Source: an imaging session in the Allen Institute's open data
# When the running stopped: inhibitory cells of the visual cortex in two states

This mouse was supposed to watch pictures and lick when they changed. Instead it ran for 39 minutes, about a kilometre and a half, then halted within a few seconds and hardly moved for the remaining 36. The pictures kept coming, so the same 812 inhibitory neurons in its primary visual cortex met the same stimuli in two very different states.

Two thirds of them became less active when the running ended, though they took about a minute to settle. A small group near the brain's surface did the opposite. The response to a repeated picture shrank by more than half, while the extra response to a new picture survived. In this circuit, the animal's state appears to set how strongly an unchanging scene recruits inhibitory cells, and at what depth.

## The circuit and the experiment

Cortical inhibition comes from several families of interneurons. From other work, parvalbumin cells inhibit the cell bodies of excitatory neurons and somatostatin cells inhibit their dendrites. VIP cells mainly inhibit other interneurons, especially somatostatin cells, which inhibit them in return. Neurogliaform cells, common in layer 1, spread slow inhibition over the dendritic tufts.

Here the calcium indicator jGCaMP8s was targeted to all GABA-releasing neurons, in a male nearly eight months old. The families cannot be told apart, so every cell-type name attached to a result below is a guess. Eight planes, each 400 µm across, were imaged 9.5 times a second at depths of 40 to 367 µm, from layer 1 to roughly layer 4. Activity is given in units of each cell's own standard deviation (SD). Cells lying above one another were no more alike than other neighbours, so double counting is unlikely.

For an hour, one of eight natural images flashed for 250 ms every 750 ms. The image changed 355 times, and 215 flashes were left out. Five minutes of grey screen came before and after, and a repeated film ended the session. The session's label places it late in the training series, when this second set of images has normally been seen before.

The mouse answered none of the changes with a lick, nor five free rewards. It did register the changes: while running, it slowed by about 6 cm/s after a change and 8 cm/s after an omission, against 1 cm/s after an ordinary flash. What follows is therefore vision without task performance, in one animal on one day.

## Most interneurons follow the active state and nearly ignore speed

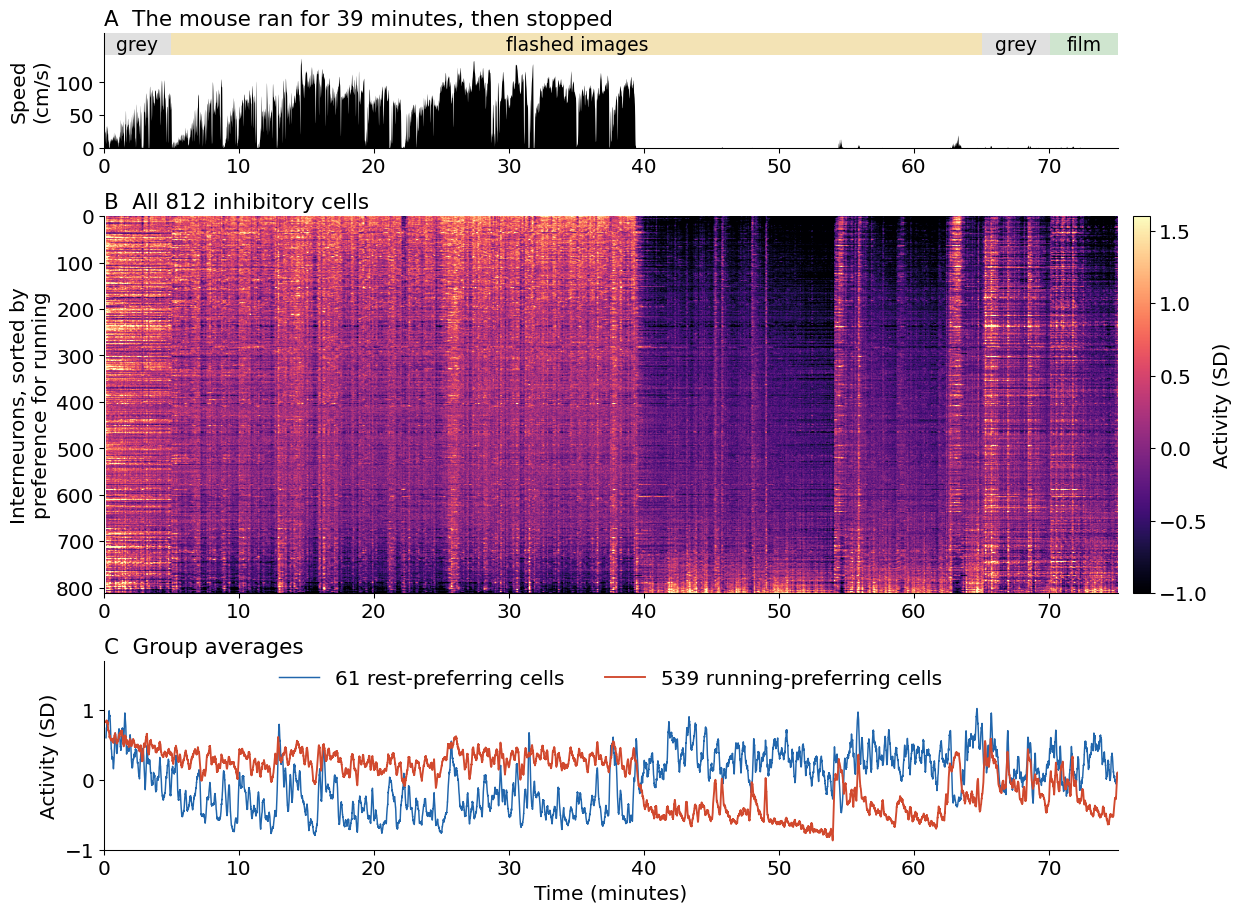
During the images, 539 cells (66%) were more active in running than at rest by at least 0.3 SD, and on average by 0.76 SD. They made up 76% of cells deeper than 140 µm but only 34% at 40 µm, in layer 1. Some of their signal may come from the surrounding mesh of labelled fibres, the neuropil. Subtracting it in full, a deliberately harsh correction, leaves 49%.

Slow fading of the indicator does not explain the drop. The five minutes on either side of the stop give almost the same fraction, 65%, whereas imaginary stops placed within the run give 4% on average. The activity also came back whenever the mouse stirred.

Speed mattered remarkably little. Call these cells' resting level 0% and their level during running, which averaged 76 cm/s, 100%. Running at 20–40 cm/s gave 94%, and running above 90 cm/s gave 105%. Late in the session, 78 seconds of shuffling at about 5 cm/s restored 95%. Halts during the long run, mostly under three seconds, left 87%. Even twitches that moved the wheel a centimetre or two raised the group, on 44 of 45 occasions, by over a third of the full difference.

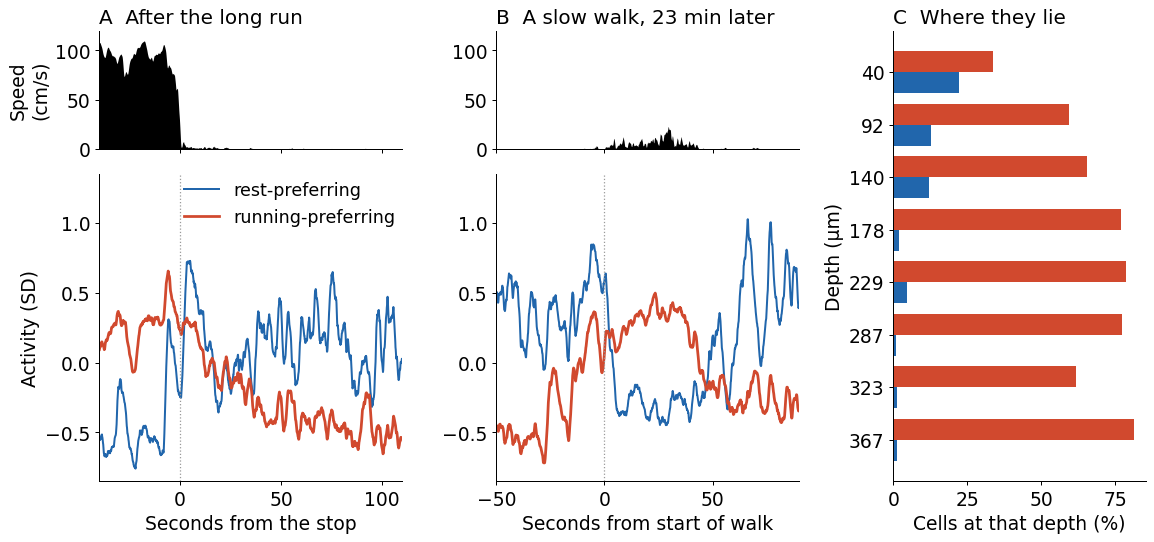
The cells switched on fast and off more slowly. After the long run they declined with a time constant of 29 seconds, although a burst of licking and small fidgets may have prolonged this. After two short late walks, about half the activity was gone within four seconds. During nearly five minutes of almost complete stillness they sank well below their usual resting level. At the first stir they climbed by a full running-to-rest difference in about two seconds.

A likely cause is neuromodulation. Cholinergic axons in visual cortex carry an almost binary signal of locomotion (Yogesh and Keller, 2024), and noradrenergic and cholinergic axons track fast and sustained arousal respectively (Reimer et al., 2016). Either could excite interneurons directly or through the local excitatory cells. No pupil measurement was available, so arousal is an inference here.

## A superficial minority is turned down by sustained locomotion

Sixty-one cells (7.5%) were more active at rest, by 0.65 SD on average. Of these, 52 lay within 140 µm of the surface. They made up 22% of cells at 40 µm, about 12% at 92 and 140 µm, and 2% below that. At 40 µm they roughly offset the running-preferring cells, so the average cell there hardly changed.

The preference is a repeatable property of these cells. Among those picked out around the stop alone, 86% dimmed again during the slow walks a quarter of an hour or more later. Their surrounding neuropil moved in the opposite direction, and 92% showed the preference with no neuropil correction at all. Movement of the brain cannot be wholly excluded, but gentle walks of 20 and 41 seconds suppressed them nearly as much as a sprint.

They are not simply the mirror image of the majority. Twitches briefly excited them, by 0.13 SD, and a walk of only nine seconds raised them by 0.6 SD. Within the long run, their second-to-second fluctuations followed those of the running-preferring cells, with a correlation of 0.73 between the two groups. Before the walk shown above, the majority began rising some 25 seconds early, while the minority stayed high until the stepping began. They also started the session highly active, although the mouse was already moving, and sank over several minutes, beginning well before the first image.

One reading is that they receive two inputs: a brief excitation shared with the whole network, and a slower inhibition that builds during sustained locomotion. Bugeon et al. (2022) found that putative neurogliaform cells range from one subtype that prefers running to another, Lamp5-Lsp1, that prefers quiet, synchronised states. The latter is a good candidate for this group. If so, stopping changes which cells inhibit the dendritic tufts, where feedback from other areas arrives.

## Rest weakens the response to repetition and largely spares the response to change

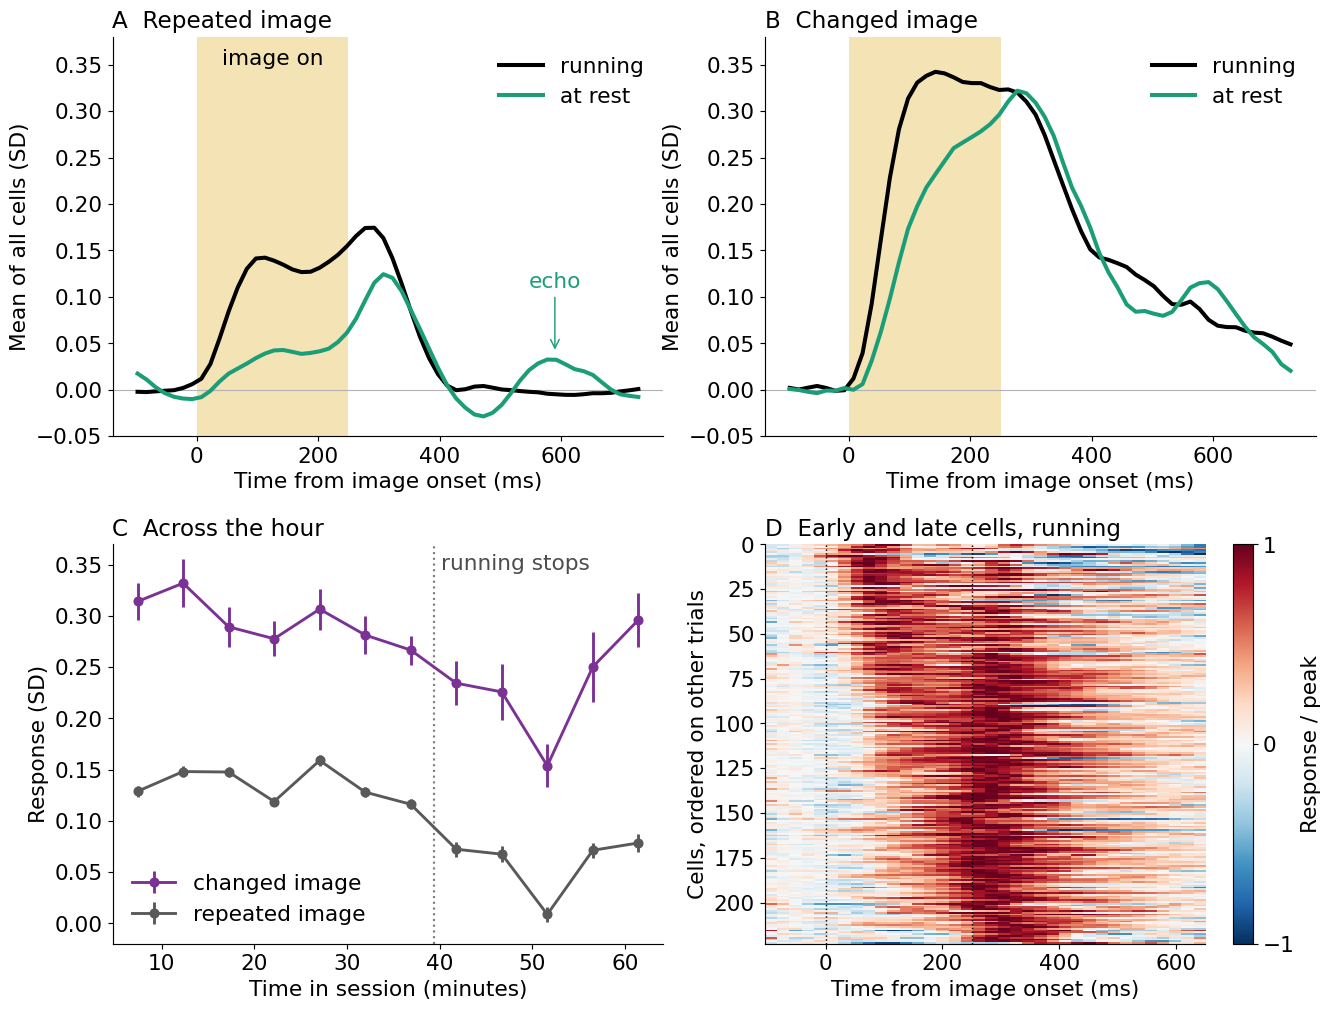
During running, a repeated image raised the average cell by 0.14 SD and a changed image by 0.29 SD. At rest the figures were 0.06 and 0.23. The extra response to a change thus stayed nearly constant, at 0.16 SD in running and 0.17 at rest. Individually, 46% of cells responded significantly more to changes during running and 42% at rest, and none responded significantly less. These fractions depend heavily on the neuropil, falling to 17% and 14% under the harsh correction.

A change evoked 2.2 times the repeated response in running and about 4 times at rest. That ratio rose for all eight images, at all eight depths, and under the harsh correction. In spike rates inferred from the calcium, its rise depended on the baseline chosen, and the extra response shrank by a third. Nor were changes easier to detect at rest, because responses varied more. A single change outdid a single repeat 89% of the time in running and 83% at rest.

The effect followed state more than elapsed time. The repeated response changed little through half an hour of running, fell around the stop, and partly recovered during the late walks, to 0.09 SD. In the stillest spell, around minute 52, it averaged only 0.01 SD, while changes still evoked 0.15. The mouse may have been drowsy then, and narrowed eyelids cannot be excluded.

Because the mouse never licked in response, the extra activity cannot reflect reward or a licking movement. Adaptation of the inputs that carry each particular image would suffice to explain it, since a new image arrives through fresh synapses. A plausible guess is that rest lowers the cells' background drive, so that adapted input often fails to reach threshold while fresh input still does.

## Some cells respond early and others late, and rest adds a delay and an echo

During running, 223 cells had a reproducible, mainly excitatory response to repeated flashes, even under the harsh correction. Some rose abruptly at image onset, while others built up through the flash and peaked just after it. The earliest quarter reached half height by about 65 ms and the latest quarter after 170 ms. The order was fairly repeatable (rank correlation 0.74, or 0.55 for cells chosen on independent flashes), and depth did not predict it (0.09). Another 120 cells were mainly suppressed, typically reaching their low point at about 410 ms. Absolute times are uncertain by a few tens of milliseconds.

Such a spread would be expected if early cells receive strong, rapidly depressing excitation, as parvalbumin cells do, and late cells receive excitation that builds with use, as somatostatin cells do. Differences in calcium handling could contribute too.

At rest the fast component suffered most. The response to a changed image reached nearly the same peak, but reached half height 40 ms later (95% interval 33–54 ms). For repeated images, the response in the first 140 ms fell to a quarter of its running size. What remained was a peak at 320 ms, a trough at 470 ms, and a second peak at 590 ms, when the screen had long been grey. The running population showed no such echo.

The 270 ms spacing corresponds to a rhythm just under 4 Hz. Familiar stimuli are known to evoke oscillations near 5 Hz in mouse visual cortex (Gao et al., 2021), and a rebound in the loop between thalamus and cortex is a plausible source. But the first peak could simply be a response to the image turning off, and the averaged echo died after one cycle. This suggests a damped rebound, not a sustained oscillation.

## Cells that climb during a missing image are cells that prefer grey

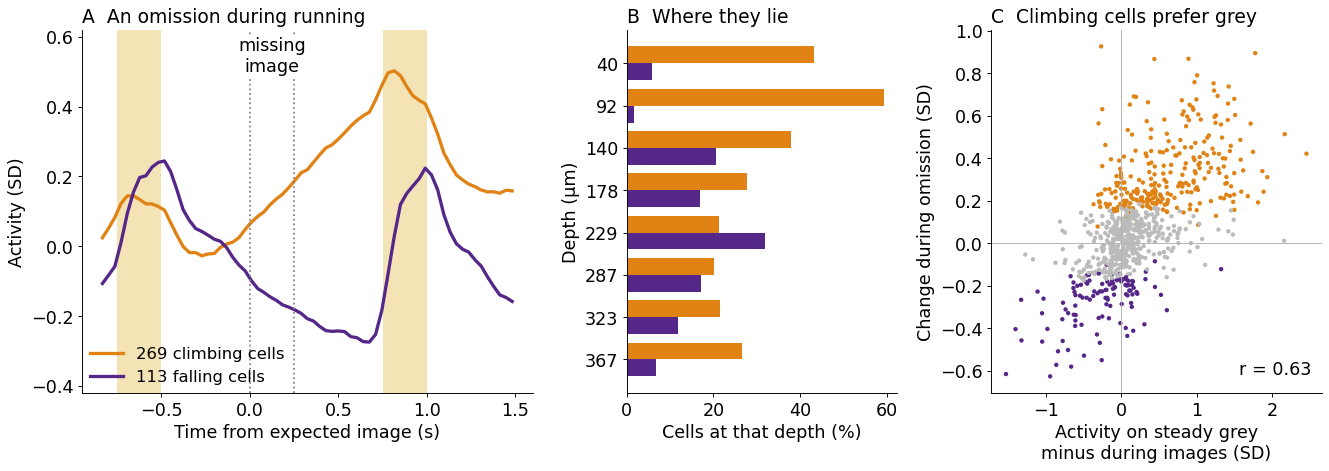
When a flash was omitted during running, 269 cells (33%) climbed and 113 (14%) fell. Ordinary flashes, tested in the same way, yielded practically no such cells. Climbers were concentrated at 92 µm, near the border of layers 1 and 2, where they were 59% of all cells, against about 20% at 229–323 µm. Falling cells were commonest at 229 µm. The climb was no smaller on trials when the mouse did not slow down.

It is tempting to call this a signal of violated expectation, but its timing argues otherwise. In ordinary gaps these cells were already rising at 0.42 SD per second just before the next image was due. Through an omission they carried on at about 0.44, with no jump when the image failed to appear. The next real image ended the climb. The same cells also favoured a blank screen: 84% were more active in the minute before the images began than in the minute after, against 14% of falling cells. Across all cells, preference for grey predicted the omission response with a correlation of 0.63, or 0.36 using the closing grey screen.

The simplest account is that each flash pushes these cells down and an omission gives them longer to recover. Their depth and behaviour fit VIP cells, which ramp in this way with familiar images (Garrett et al., 2020). Image-driven somatostatin cells could supply the push. Electrical recordings in the same task also show uninterrupted ramps in visual cortex (Nitzan and Buzsáki, 2025).

Rest blurred this division. The climbers kept only about half their rise, and the falling cells stopped falling. At 229 µm and deeper, where the two had cancelled in running (0.01 SD), the average cell now rose by 0.10 SD. This deep rise was smaller under the harsh correction but remained significantly above its running value. About fifty cells climbed significantly only at rest, though most that climbed at rest had also done so in running. Perhaps each flash leaves the resting network in a longer trough, from which deep cells also have to recover. Climbing during omissions was thus partly a property of the state, and would be an unsafe label for a cell type.

## Interneurons carry the identity of the image

Interneurons are often described as pooling their neighbours' activity indiscriminately. Here 84% distinguished among the eight images during running, though modestly: on held-out flashes, the best and worst images typically differed by just under 0.4 SD. Together they identified a repeated image on 99% of held-out flashes, where chance is 12.5%. At rest about a third of cells were selective, or half after discounting slow swings in activity, against 75% for an equal amount of running. The population still scored 89%, and 77% even in the stillest spell. About half the cells also followed the film reliably.

Preferences shifted with state. Among cells selective in both states, they correlated at about 0.7 between separate stretches of the same state, but only 0.5 between states. A change in gaze or pupil size could produce this as easily as a change in the cortex.

Selective cells in different planes had more similar preferences when 15–50 µm apart sideways (correlation 0.26) than when over 300 µm apart (0.11), though the harsh correction roughly halves both figures. They may inherit their selectivity from the local patch of the visual map.

The pattern was also strikingly sluggish. It lay mainly in a level built up over several flashes: the rise evoked by one flash identified the image only 36% of the time in running. On the first flash of a new image, the pattern still indicated the previous image 92% of the time. It indicated the new one on 74% of second flashes and 93% of third flashes. This looks like a memory, but inferred spike rates switched on the first flash, so calcium accumulating across flashes is the likelier explanation.

## Activity without a stimulus shares the background of evoked activity

The cells remained active on the grey screen and fluctuated together. The average pair correlated at 0.07 in the opening period, when the mouse ran, and at 0.15 in the closing period, when it sat and fidgeted. The harsh correction halves both. Coupling weakened only gradually with distance, from 0.08 for near neighbours to 0.05 beyond 300 µm in the opening period.

Pairs that fluctuated together on the opening grey screen also tended to vary together in level from flash to flash during running. The two patterns of coupling correlated at 0.42, but at only 0.07 when just the rise evoked by each flash was counted. The match with flashes at rest was 0.16, and with similarity of image preference 0.12. The closing grey period resembled both running and resting flashes (0.50 and 0.43), perhaps because it mixed stillness with bursts of arousal.

Spontaneous activity in these interneurons therefore has much in common with the background on which images arrive, and little with the images' content. Shared modulatory input and connections within cell families may decide which cells move together.

## What this session adds

That running recruits many interneurons, and that some ramp during omissions, was already known. This session shows how little movement the recruitment needs, how long it can outlast a run, and how strongly the cells that oppose it cluster near the surface. It also suggests that a resting cortex withdraws much of its inhibitory response to a repeated scene while keeping most of its response to change. All of this rests on one long transition and a few short reversals. Excitatory cells were not recorded, so the effect of this inhibition on its targets remains unmeasured.

